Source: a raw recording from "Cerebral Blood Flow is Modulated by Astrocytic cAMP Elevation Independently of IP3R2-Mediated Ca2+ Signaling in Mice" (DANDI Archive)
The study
The authors ask whether a rise in cAMP in astrocytes, which wrap the brain's blood vessels, changes vessel diameter, and whether that needs calcium release through the IP3 receptor type 2 (IP3R2). bPAC, a bacterial enzyme that makes cAMP under blue light, is expressed in mouse cortical astrocytes by AAV.

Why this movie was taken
It is one of many recordings, of IP3R2 wild-type and knockout mice, with startle and whisker stimulation as comparisons. Here an awake wild-type male, 14 weeks, with bPAC gets one 1 s blue-light pulse (14.2 to 15.2 s). Somatosensory cortex is seen from above with a one-photon macroscope. Left: fluorescence of a red astrocytic calcium indicator, brighter as calcium rises; vessels are dark and single cells are not resolved. Right: smoothed change from the first 14 s, mid-grey none, white +20%, black -20%. The even flash during the pulse is light leaking into the camera. Blood volume, movement and bleaching also change brightness; neither motion nor bleaching is corrected. Excerpt of raw frames 255-704 of 1600, three averaged per frame (about 0.6 s), 0 to 89.4 s. Scale not recorded; the picture may be rotated or mirrored. Not chosen for its content, so it may be uneventful.

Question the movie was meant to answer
Does the astrocytic calcium signal, or the appearance of the vessels, change after the blue-light pulse, and if so when, where and in which direction?

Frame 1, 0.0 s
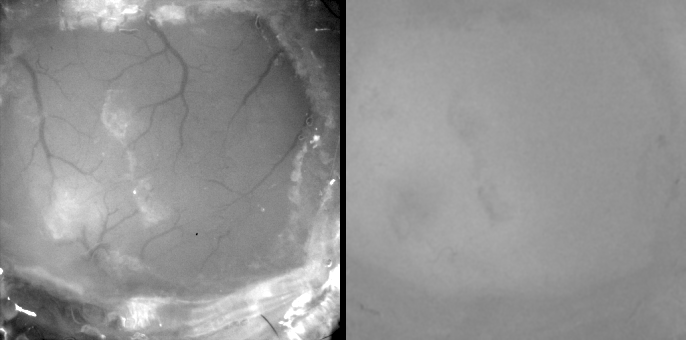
Astrocytes tile the cortex in a continuous sheet, and their endfeet wrap the arterioles, capillaries and venules that supply the neurons. Known from other work, transmitters such as noradrenaline raise astrocytic calcium, largely by IP3-driven release from the endoplasmic reticulum through IP3R2, while Gs-coupled receptors raise cAMP. Here bPAC will make cAMP inside these cells directly, bypassing the receptors, to test whether cAMP alone changes vessel diameter and whether calcium takes part. This wild-type mouse has IP3R2, so that release route is available.

The light is still 14 s away. Pial vessels branch across the surface, dark because haemoglobin absorbs light and blood carries no indicator; arteries and veins cannot be told apart safely. The diffuse signal between them pools many astrocytes through the tissue depth. Several brighter patches, the largest beside the lower branching vessels, probably reflect dense indicator expression or tissue altered by injection or surgery, rather than high calcium.

The astrocytes may already be slightly active. The patchy side of the cortex sits 6 to 7% above its baseline mean, the far side about 3% and the largest bright patch about 4%. A spontaneous, shared calcium elevation, perhaps with arousal, would fit; blood volume could contribute. No front is visible.

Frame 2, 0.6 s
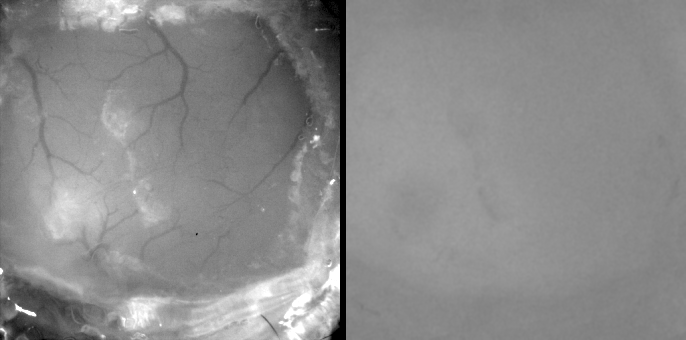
The astrocyte network is coming down from its shared elevation: no calcium wave starts or spreads, and the pial vessels keep the same course and apparent width. The patchy side of the cortex eases by about 2 percent, from roughly 7 to 4% above its baseline mean, and the far side by little more than 1 percent, without a front. The bright patches still sit a little below their surroundings.

A fall that is graded across the cortex and lasts more than one frame suits astrocytic calcium, which usually rises and falls over seconds, better than a shift of the brain. Slightly more blood absorbing light could look similar. The faint dark outlines along the patches soften as the surrounding elevation shrinks, as expected if the patches simply change less. With bPAC not yet activated, this sets the size of drift that a later response must exceed.

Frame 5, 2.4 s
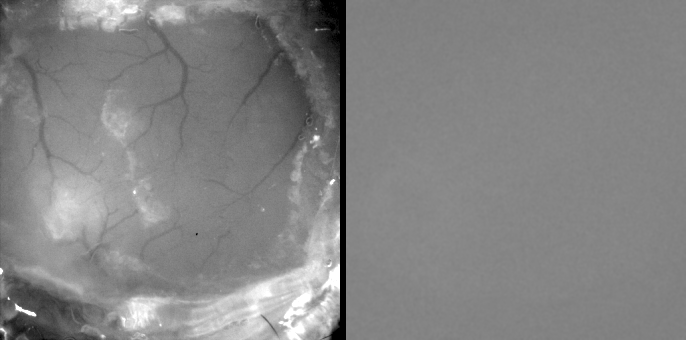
The astrocyte network settles towards its resting level: the elevation on the patchy side of the cortex fades smoothly by about another 3 percent over 1.8 s, to little more than 1 percent, leaving the change map almost even. The far side falls by only about a percent. The decline has no front, and the pial vessels show no visible change in width.

The bright patches lose their relative deficit as the surrounding cortex comes down, so they took less part in the elevation than their surroundings. Much of their light may come from fluorescence that does not follow calcium, which would dilute any fractional change there.

A shared calcium fluctuation ending would fit this time course, perhaps following a brief shift in arousal, but behaviour is not shown and a blood-volume change could look similar. Early bleaching is unlikely, because this excerpt starts about 50 s into the recording and the fall is quick and uneven. The light pulse is still about 12 s away, so bPAC is not the cause.

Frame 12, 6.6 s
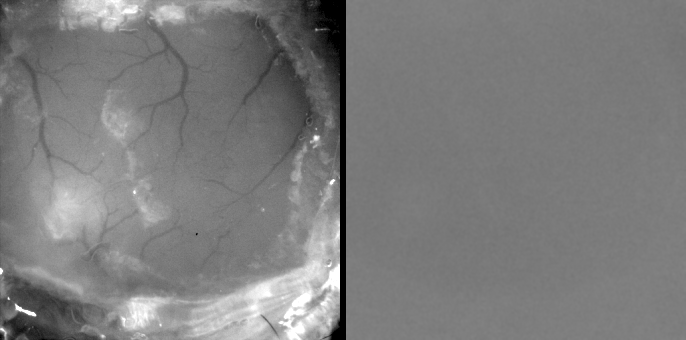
The astrocyte network finishes settling and then holds a low resting level. Fluorescence falls by another percent or two across the cortex, mostly within the first second or so, then stays nearly flat to 6.6 s, just below its baseline mean. The fall has no front or focus, and the pial vessels keep their course and apparent width.

The largest bright patch now sits very faintly above the cortex around it, the reverse of its earlier deficit. That supports the idea that it simply changes less in either direction, because much of its light does not follow calcium.

A decline that levels off fits the end of a brief shared fluctuation better than bleaching, which should continue steadily. Calcium in many astrocytes probably drifted back to rest together, most on the patchy side, although a rise in blood volume could dim the cortex without a visible change in the large vessels. bPAC is still unactivated, so a spontaneous swing of 7 to 8 percent on the patchy side, counted from the start, belongs to the baseline.

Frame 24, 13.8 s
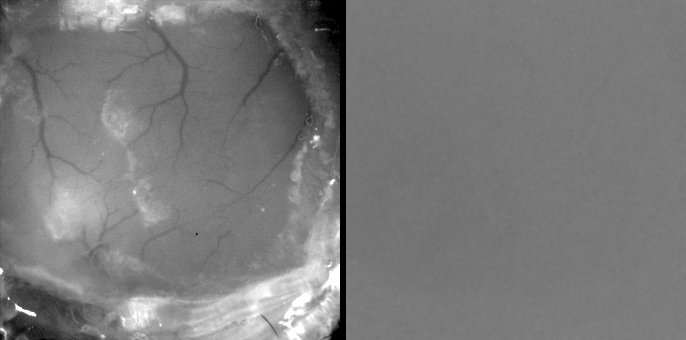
The cortex makes one more small, slow swing before the light pulse. Fluorescence rises by about a percent to near its baseline mean at roughly 9 to 11 s, then slips to 1 to 2 percent below it by 13.8 s, a little more on the patchy side. No calcium wave starts or spreads, and the pial vessels look unchanged in width.

The change map now carries faint vessel traces: slightly light along some large branches near 10 s, when the tissue is brighter, and slightly dark by 12.6 to 13.8 s, when it is dimmer. Blood volume falling and then rising would move vessels and tissue together in this way, and slow spontaneous vasomotion is well known in awake cortex. The rise is also about equal on the far and patchy sides, unlike the graded elevation at the start, when the vessels were not clearly lightened. This swing therefore looks mainly like blood volume, whereas the first drift fits shared astrocytic calcium better; slight brain movement could contribute. bPAC is still unactivated, so a later response must exceed these swings.

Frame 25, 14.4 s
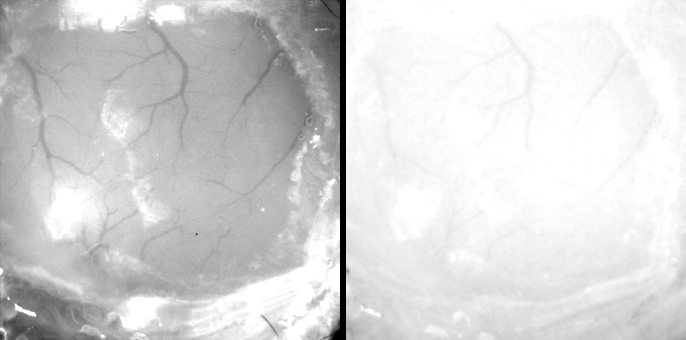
The blue pulse is now on, so bPAC in the astrocytes should be absorbing light and starting to convert ATP to cAMP. From other work, bPAC stays active for many seconds after illumination, so cAMP should keep rising beyond the pulse, but nothing here reports it directly.

The sudden brightening across the cortex and the surrounding bone is light leak, not calcium: it appears everywhere within one 0.6 s step, without a front, and also outside the brain. A uniform offset would raise the dark vessels most in fractional terms, yet they gain least and the bright patches strongly. The extra light therefore probably comes out of the tissue, as reflected blue or blue-excited fluorescence, with haemoglobin absorbing it over vessels. Their dark traces are not evidence of dilation, and their visible widths look unchanged.

Any calcium change is masked until the pulse ends. Some red calcium indicators also brighten briefly after blue light, so the first seconds afterwards need caution.

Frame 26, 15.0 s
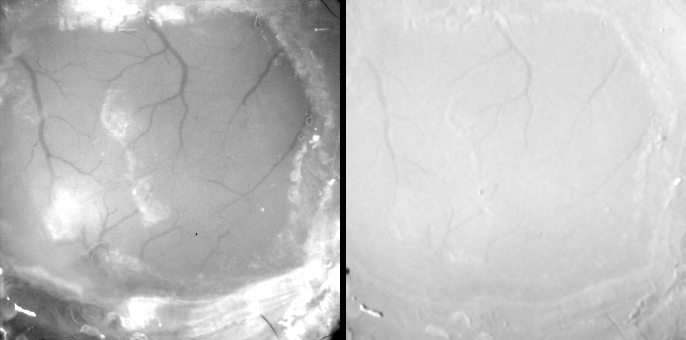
BPAC in the astrocytes is at the end of its light pulse, and cAMP is probably building up, but this frame cannot yet show whether calcium follows. Fluorescence falls from above the top of the scale to roughly 10 to 15% above baseline, almost evenly over cortex and surrounding bone. This frame averages raw frames on both sides of light-off, so a remnant of leaked light explains most of that, and the drop is not calcium falling. A small calcium rise, or blue-light brightening of the indicator, could be hidden underneath.

The vessels still gain less than the tissue, and their courses and apparent widths are unchanged, so neither dilation nor constriction is evident. The bright patches no longer gain clearly more than nearby cortex, so I relied too heavily on them earlier.

Paired light and dark edges along bone and fixed specks suggest that the preparation shifted slightly. The mouse may have moved, possibly in reaction to the light, so arousal could contribute to any later calcium change.

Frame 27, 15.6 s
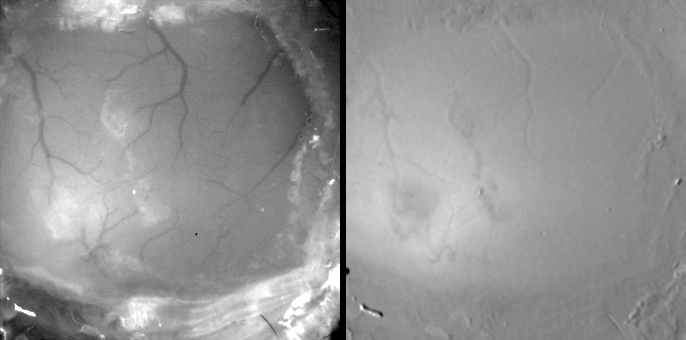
The astrocytes on the patchy side of the cortex have probably begun a calcium rise, now that the light is off and no longer masks it. Fluorescence is roughly 12% above baseline beside the large bright patch and 9 to 10% on the wider patchy side. It fades smoothly to about 3% on the far side, while the surrounding bone is near baseline. This exceeds the earlier drift, and the near-even 15.0 s frame showed no such focus, so leaked light alone does not explain it.

bPAC-made cAMP could drive this rise, as could arousal caused by the light. Blue-light brightening of the indicator remains possible and should decay rather than build; in R-GECO1 its half-life is under 1 s (PMC3586699). The patch core gains less than the tissue around it, which again suggests that much of its light does not follow calcium and makes dense functional indicator less likely.

The vessels keep their apparent widths. Their paired light and dark edges, like those on bone, indicate slight movement rather than dilation or constriction.

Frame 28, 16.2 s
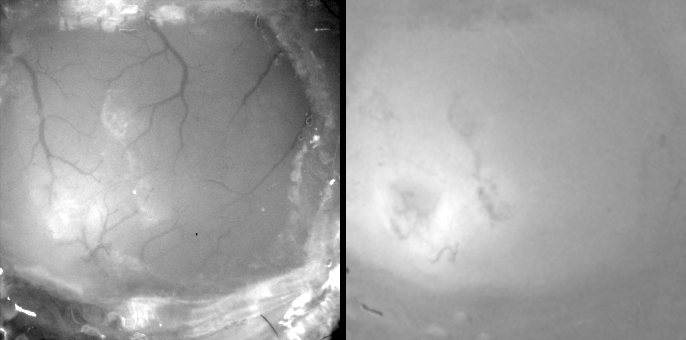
The astrocytes on the patchy side of the cortex are raising their calcium further, about 1 s after the light ended. Fluorescence climbs to about 17 to 19% above baseline beside the large bright patch and about 14% on the wider patchy side. The far side reaches 4 to 5%, and the rise grows in place without a travelling front. Because it builds in the dark, decaying leaked light or blue-light brightening of the indicator cannot explain it alone.

bPAC-made cAMP probably drives this, perhaps through IP3R2 release, but arousal could contribute. The broad gradient resembles the elevation at the start, before any light, so much of it probably follows indicator expression or tissue responsiveness. What differs is the excess beside the patch, which did not stand out then and may reflect strong bPAC expression or light. The patch core still lags, consistent with a large calcium-insensitive background.

The paired vessel edges largely disappear, so the brain has moved back. One curved lower vessel stays darker than its surroundings, but without visible widening this does not establish dilation.

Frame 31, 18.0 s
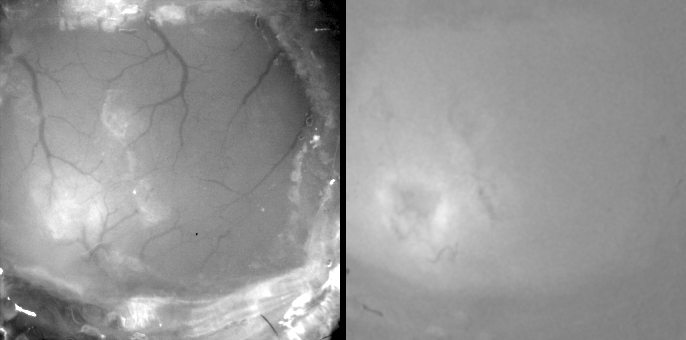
The astrocytes' calcium rise peaks at about 16.8 s, some 1.6 s after the light ended, and then starts to fall. Fluorescence reaches roughly 20% above baseline or slightly more beside the large bright patch. By 18.0 s the surrounding patchy side is down from about 15 to 9 or 10%, with a brighter strip of about 14% persisting next to the patch, and the far side is down to about 3%. The decline happens in place, without a retreating front.

Pumps returning calcium to the endoplasmic reticulum and out of the cell probably outpace release. In other work cAMP outlasts a bPAC flash by many seconds (PMC8522238), so calcium probably is not simply tracking cAMP: release may be self-limiting, or a brief arousal response may contribute. Increased blood volume could also dim the tissue at this delay.

The pial vessels show no visible change in width. The curved lower vessel's contrast weakens along with the tissue signal, so its darkness probably reflects a smaller fluorescence gain there rather than dilation.

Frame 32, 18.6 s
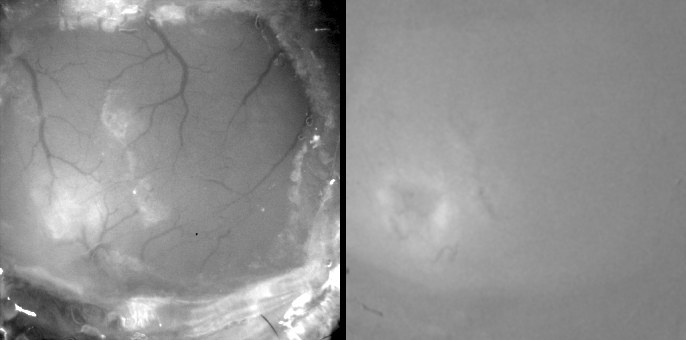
The astrocytes keep lowering their calcium, about 3.4 s after the light ended. The patchy side loses nearly another 3 percent, leaving it about 7% above baseline, while the far side loses about 1 percent and is near 2%. The elevation shrinks in place, without a wave leaving the patch.

Two small areas flanking the patch hold on longest: the strip on the side of the lower branching vessels is still above 10%, with a slightly weaker spot opposite. These astrocytes may express more bPAC or indicator, so that more cAMP sustains release there, or they may simply be falling from a higher peak. The patch core between them stays low, as expected if much of its light ignores calcium.

The pial vessels keep their apparent widths, and the curved lower vessel's trace fades further with the tissue. Blood volume could still contribute to the general dimming, but would not readily explain the two persistent areas.

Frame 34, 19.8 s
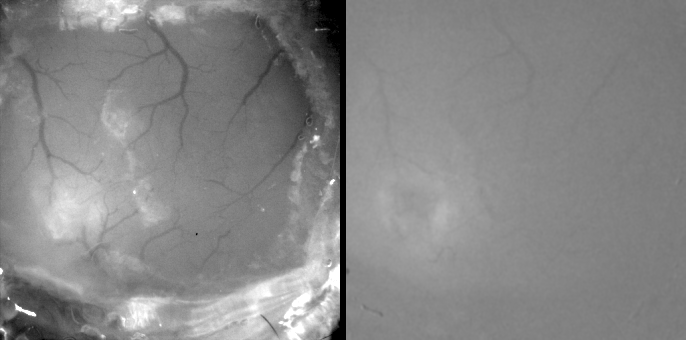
Blood now seems to be joining the response: as the astrocytes' calcium keeps falling, the large pial vessels probably begin to absorb more light. Thin dark traces, barely hinted at by 19.2 s, are clear at 19.8 s, about 4.6 s after light-off, along the main vessel trees on both sides of the cortex. They lack the paired light edges of a sideways shift, and the tissue dims by nearly 3 percent.

More blood in these vessels, from slight dilation, would fit, and cAMP-driven or arousal-related hyperaemia could each supply it. However, the traces amount to less than 1 percent, stronger than the dark ones before the pulse but of the same kind, and come without measurable widening. Slow vasomotion or a small focus change could also produce them. Their spread well beyond the calcium focus favours a shared cause over purely local astrocyte action.

The two areas flanking the large patch fade in place, the stronger to perhaps 7 to 8% above baseline, so calcium there is still above rest.

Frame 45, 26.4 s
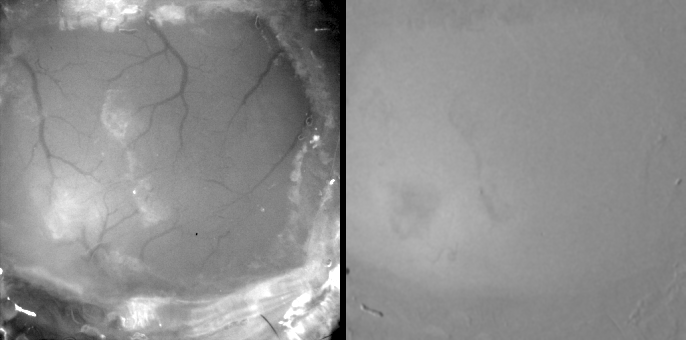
The astrocytes near the large bright patch only partly finish their calcium response before the cortex brightens again in much the same pattern. The fall slows from about 20 s. At 22.8 s the flanks of the patch are still about 4% and the patchy side 3% above the baseline mean, some 5 to 6 percent above their level just before the pulse, while the far side is near baseline. From about 23.4 s the patchy side climbs to about 6% and the flanks to nearly 8% at 26.4 s, with no front; the far side gains about 2 percent.

The large patch and the chain of smaller ones lag, as in the elevation at the start, but here the tissue flanking the patch is again highest, which it was not then. Renewed calcium release in the cells that responded first therefore fits at least as well as a spontaneous shared fluctuation. Slight displacement of bone and cortex at 24.6 to 25.2 s suggests movement, so arousal may contribute, as may lingering cAMP or less blood absorbing light.

The large vessels' dark traces are strongest near 20 s, then wane and largely vanish by 26.4 s, without visible width change. That weakens my suggestion of dilation and favours slow vasomotion or a small focus change.

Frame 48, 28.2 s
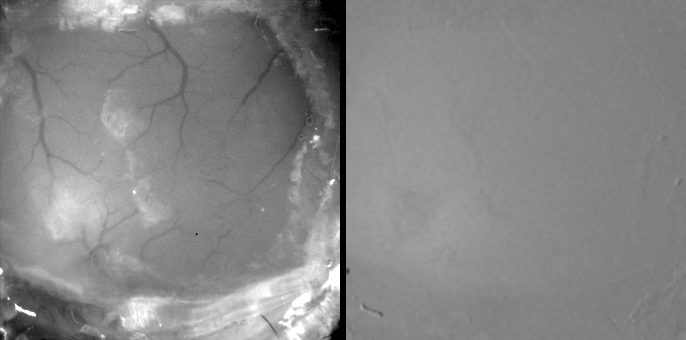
The astrocytes' second, broad rise proves short-lived: it tops out at about 26.4 s and then recedes together across the patchy side. Fluorescence there falls by 2 to 3 percent over 1.8 s, and by about 3 percent beside the large patch, leaving both about 4% above baseline. The far side changes less, and no front retreats across the tissue.

The large patch and the smaller chain lose most of their relative deficit as the surrounding cortex comes down, as they did before the pulse. That behaviour is common to every graded calcium swing so far and does not identify the cause. Because the flanks rose and fell most, as in the first response, an arousal-linked fluctuation and release promoted by lingering cAMP both remain possible. A return of blood volume could also dim the tissue, but the large vessels show only faint traces and no visible widening.

The paired edges on the bone persist while the cortex dims, so the small displacement alone does not set the brightness.

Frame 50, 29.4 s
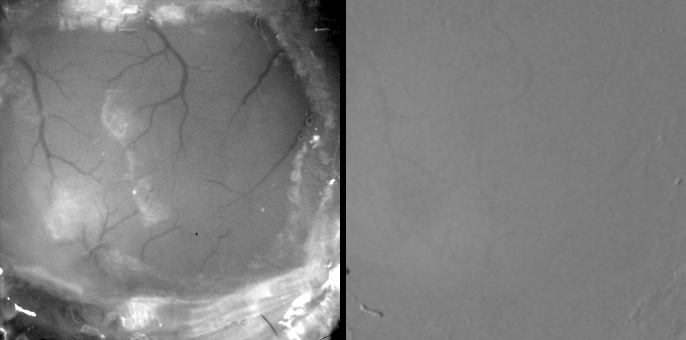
The astrocytes' second, broad calcium rise is almost over, and the large pial vessels probably begin to absorb more light again. The patchy side loses another 2 percent or so, mostly by 28.8 s, ending about a percent or two above baseline, and the large patch's deficit nearly disappears. The far side settles at or just below baseline, with no front.

As the tissue dims, thin dark traces return along the vessel trees on both sides of the window, faint at 28.8 s and clearer at 29.4 s, mostly without paired light edges. They follow the second peak by about 3 s, much as those at 19.8 s followed the first, and similar traces accompanied dimming before the pulse. This favours a recurring blood-volume swing, perhaps coupled to arousal, over an effect specific to bPAC-made cAMP. Part of the dimming may therefore be blood absorption rather than falling calcium. No vessel visibly widens, so dilation remains unproven, and a slight focus change is still possible.

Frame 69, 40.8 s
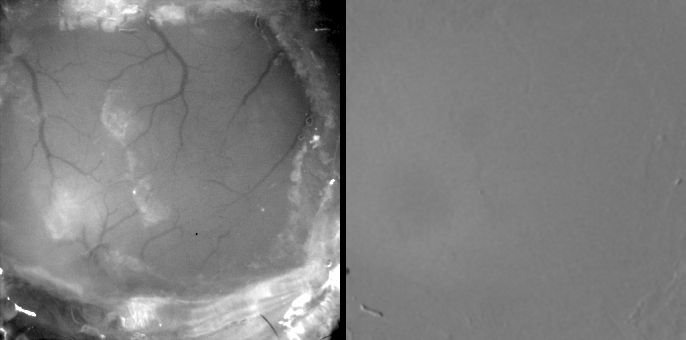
The astrocytes on the patchy side keep making small, broad swings while the tail of the response fades slowly. The patchy side brightens again by about 2 percent at 30.6 s, falls back by 34.8 s, and makes a weaker rise near 37.2 s, with no front. Spontaneous arousal-linked calcium, with some blood volume, could explain these swings. At 40.8 s the patchy side and the flanks of the large patch still lie 2 to 3 percent above their level just before the pulse, while the far side has returned to it. That gradient is the one seen in the response, so calcium there has probably not quite reached its earlier low level.

A diffuse zone over the large patch stays about a percent below its surroundings through 40.8 s, even when the neighbouring cortex is near its baseline mean. It does not show calcium below rest, because the patch itself is still above its level just before the pulse. It has simply kept a smaller gain, as a large calcium-insensitive background would predict.

The vessels' dark traces fade without visible width change, so no lasting dilation is evident.

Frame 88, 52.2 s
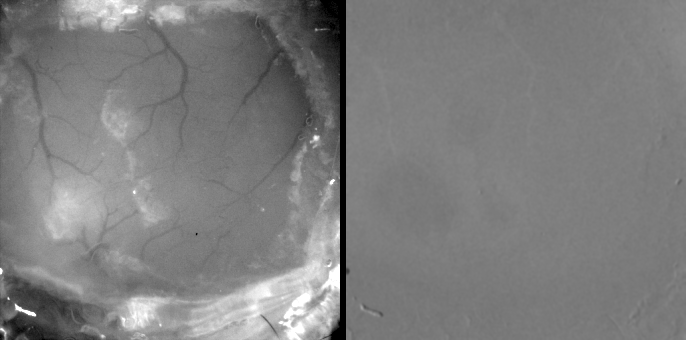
The tissue over and beside the large bright patch lags its surroundings a little more clearly, while the rest of the response's tail fades. The darker zone is faint at 42.6 s, clearer after about 45 s and ends about a percent below the neighbouring patchy cortex, with the flanks now as low as the core. It stays in place and does not spread as a wave. It is still no lower than just before the pulse, so calcium below rest is not shown. The flanks may be losing their remaining calcium elevation faster, or local bleaching or extra capillary blood may dim them.

At about 50 to 51.6 s the whole cortex brightens by about 2 percent, as much on the far side as on the patchy side, while the patches lag. This evenness differs from the graded calcium swings. A dim corner beyond the bone brightens too, so movement or stray light probably contributes.

By 52.2 s, thin light traces follow large vessels on both sides. Less blood absorption, from slight constriction or vasomotion, would fit both the vessels and the even brightening, but no vessel visibly narrows.

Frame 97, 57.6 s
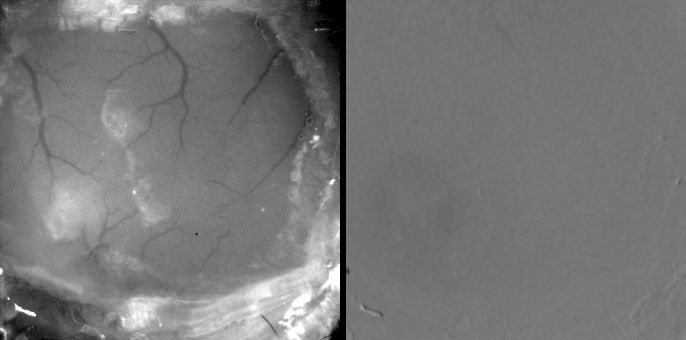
The astrocytes flanking the large bright patch slip slightly below their signal of just before the pulse, about 42 s after it. The whole cortex dims by about 2 percent, roughly half of it by 54 s, and the even dark zone over the patch loses contrast. It resolves into a weak ring, about a percent below the wider patchy side, darkest beside the lower branching vessels and on the opposite flank, with the core less affected.

These flanks also held their fluorescence longest during the first response. Compared with just before the pulse they are down by a little over 1 percent, but the far side and even the bone are down by about half a percent, so part of the loss is probably bleaching or another shared drift. Lower calcium could explain the small remainder; so could faster bleaching of indicator-rich tissue or local blood. The core's smaller change does not exclude bleaching, because much of its light may not come from the indicator.

The light traces along the large vessels fade with the general dimming, and one thin branch near the patch lightens briefly at 55.2 to 56.4 s. Vasomotion would fit, but no vessel visibly changes width.

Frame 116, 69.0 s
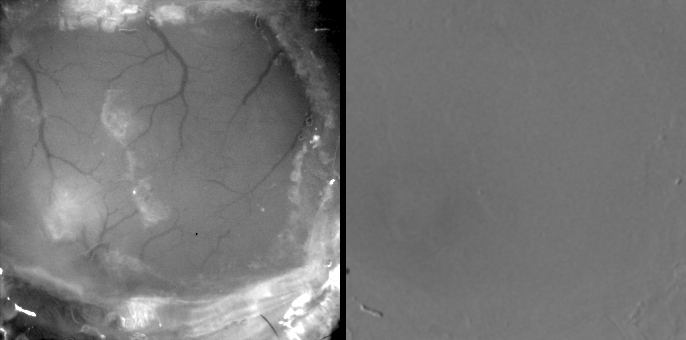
The astrocytes flanking the large bright patch stay slightly below their signal of just before the pulse nearly 54 s after it. The ring keeps its place, with the flank beside the lower branching vessels usually darkest, about a percent below the wider patchy side, and the core less affected. The surrounding cortex swings up by about a percent near 66 s and back by 69.0 s, equally on the far side, so the ring blends into a broader deficit, without a front.

From other work, cAMP raised by a brief bPAC flash decays within tens of seconds, so the local part would need a slower after-effect, such as incompletely refilled stores, which is a guess. Bleaching of the indicator probably supplies much of the broad part and could add to the ring.

Faint light traces follow the large vessel on the patchy side from about 63 s, are clearest near 66 s when the tissue is brightest, and weaken by 68.4 to 69.0 s as it dims. Vessel and tissue moving together across the whole cortex fits a slow blood-volume swing; no vessel visibly narrows.

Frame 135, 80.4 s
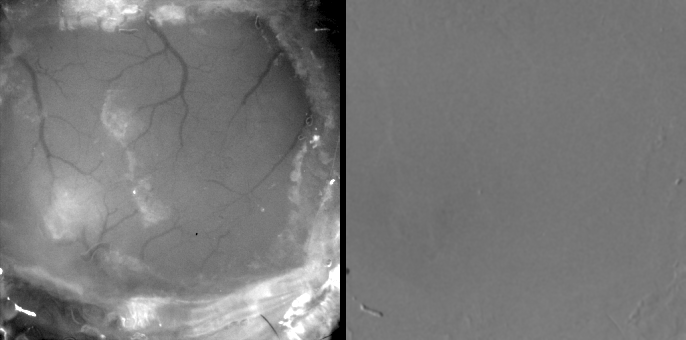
The astrocytes flanking the large bright patch still sit a little below their surroundings 65 s after the pulse, while the cortex makes another small, shared swing. The whole cortex, far side included, regains about a percent by 74.4 s, slips back by 76.2 to 76.8 s and is slightly brighter again by 78.6 to 80.4 s, without a front. As it does, the broad deficit eases, leaving the weak local one, under 1 percent and darkest on the flank beside the lower branching vessels. Bleaching would not reverse, but a small reversible swing can ride on it, so it may still underlie part of the broad deficit. The flank deficit could be a slow after-effect, such as incompletely refilled stores, but this is a guess.

The light trace along the large vessel on the patchy side is clearest at 74.4 s, fades by 76.2 to 76.8 s and returns by 80.4 s. Its rise and fall with the tissue, equally on both sides of the cortex, again favours slow blood-volume swings over calcium. No vessel visibly changes width.

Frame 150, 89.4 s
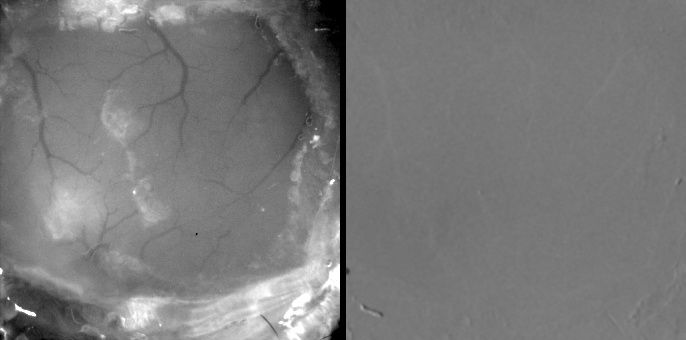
The astrocytes flanking the large bright patch end close to where they were just before the pulse. They still read about 2 percent below the baseline mean, but so did they at 13.8 s, because that mean includes the early spontaneous elevation. Only a local lag of somewhat over half a percent behind the wider patchy side remains, while the whole cortex brightens by up to a percent by 89.4 s. Slow store refilling, local bleaching or blood could explain so small a difference.

Faint light traces return along large vessels on both sides as the tissue brightens. This fits slightly less blood during another slow vasomotor swing, although small movement could contribute; no vessel visibly narrows.

Overall, the clear event after the light is a calcium rise on the patchy side, strongest beside the large patch. It peaks within about 2 s, falls by roughly two thirds to three quarters within 7 s, and rises again near 26 s before fading slowly. bPAC-made cAMP probably triggered it, but arousal and the IP3R2 requirement remain unresolved in this movie, and lasting dilation is not shown.

